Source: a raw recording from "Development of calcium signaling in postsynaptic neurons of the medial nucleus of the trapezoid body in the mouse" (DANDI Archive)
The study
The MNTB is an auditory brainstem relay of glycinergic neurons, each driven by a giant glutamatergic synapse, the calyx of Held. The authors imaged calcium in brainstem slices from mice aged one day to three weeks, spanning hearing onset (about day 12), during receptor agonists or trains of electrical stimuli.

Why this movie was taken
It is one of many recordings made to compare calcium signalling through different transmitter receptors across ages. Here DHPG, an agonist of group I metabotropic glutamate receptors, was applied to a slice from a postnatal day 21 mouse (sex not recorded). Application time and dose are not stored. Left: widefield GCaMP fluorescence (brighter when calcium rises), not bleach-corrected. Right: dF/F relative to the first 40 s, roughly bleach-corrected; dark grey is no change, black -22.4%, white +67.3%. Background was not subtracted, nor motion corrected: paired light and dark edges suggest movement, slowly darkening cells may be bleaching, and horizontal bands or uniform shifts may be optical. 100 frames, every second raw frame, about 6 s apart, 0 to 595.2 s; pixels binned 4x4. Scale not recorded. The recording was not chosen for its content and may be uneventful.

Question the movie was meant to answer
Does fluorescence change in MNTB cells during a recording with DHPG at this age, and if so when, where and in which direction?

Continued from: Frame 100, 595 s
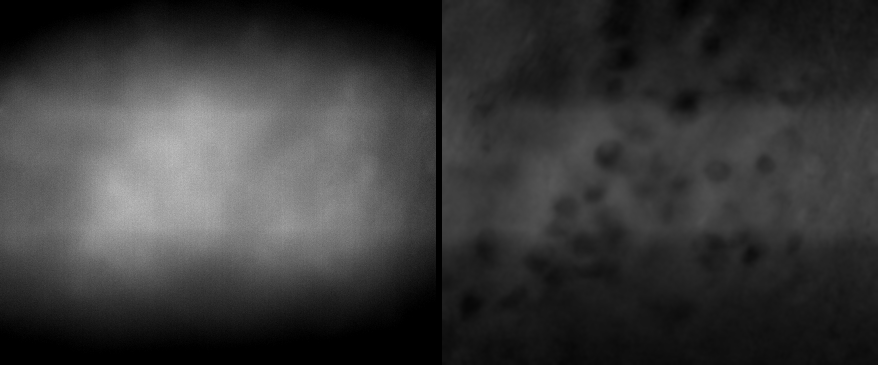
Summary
MNTB principal neurons are glycinergic relay cells that the calyx of Held drives mainly through fast AMPA receptors. Group I metabotropic receptors offer a slower route, which in other neurons acts through Gq and IP3 to release stored calcium or opens cation channels. DHPG tests that route directly.

At 0 s the neurons are sharply outlined, with varied GCaMP brightness. They drift and lose focus from the first frames to the last, fastest early, some moving by about half a soma diameter. In dF/F, the places where bright somata first lay darken accordingly: on average about a quarter of the final deficit is present by 78 s, half by 156 s, three quarters by 253 s and over nine tenths by 403 s. Cells at the margins come into clearer view and fade again as the focal plane passes. The repeated outer-field steps involve cells, neuropil and background together, so they are optical. Drift and lost focus probably explain most of the darkening, with bleaching contributing. Similar dark somata and blurring appear when NMDA was given to a slice from the same animal, so the pattern is not specific to DHPG.

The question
Fluorescence does change in MNTB cells, but downward: scattered somata in and around the cluster darken from the first minute, mostly before about 250 s, and stay dark to 595 s. I saw no somatic rise attributable to DHPG. The one partial exception is the small bright cell above the cluster, whose lead over its surroundings grows smoothly from about 10% at 36 s to 13% at 234 s as it sharpens, then falls below 5% by 583 s; focus explains this best.

The movie answers only partly. When central somata are followed as they drift, their fluorescence relative to their surroundings declines smoothly, and a rise of 2% lasting about 24 s would have stood out. Another DHPG recording at P21, from a different animal, shows two adjacent neurons brightening in place by about 4 to 5% within 12 s, so a somatic rise can be seen in this kind of slice, whatever triggered it. Against that, defocus dilutes signals here more and more, and events shorter than the 6 s sampling could be lost. Drug arrival is unknown and no stimulus shows that these cells could respond, so the movie cannot establish that the receptors are uncoupled at P21.

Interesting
1. Somata dim at different times: half the final deficit is reached between about 70 s and beyond 400 s, and a cell beside the cluster that is faint in dF/F at 253 s is a clear dark disc by 403 s. This could reflect depth and unequal drift, unequal bleaching or, less likely, falling resting calcium. I am sure of the difference but not the cause. Repeated z-stacks with a calcium-insensitive structural label, with and without DHPG, would separate these.

2. The slice moves and loses focus from the start, and different parts move by different amounts. It might be relaxing mechanically, settling under perfusion, or swelling. I am confident of the movement; its steady onset gives no sign that DHPG triggers it. Vehicle application with logged solution timing and focus tracking would test it.

3. Neurons differ at rest: some have bright rims around paler centres, while others look more filled. This could reflect nuclear exclusion of GCaMP, variable expression, depth or poor health; in neonatal cortical slices, filled neurons are linked to injury and calcium overload [PMC11232372]. I am only moderately sure of the difference, given the out-of-focus light and the saturated display of the brightest soma. Confocal imaging with a nuclear stain and viability dye, followed by an ionomycin or high-potassium challenge, would show which cells can still report calcium.

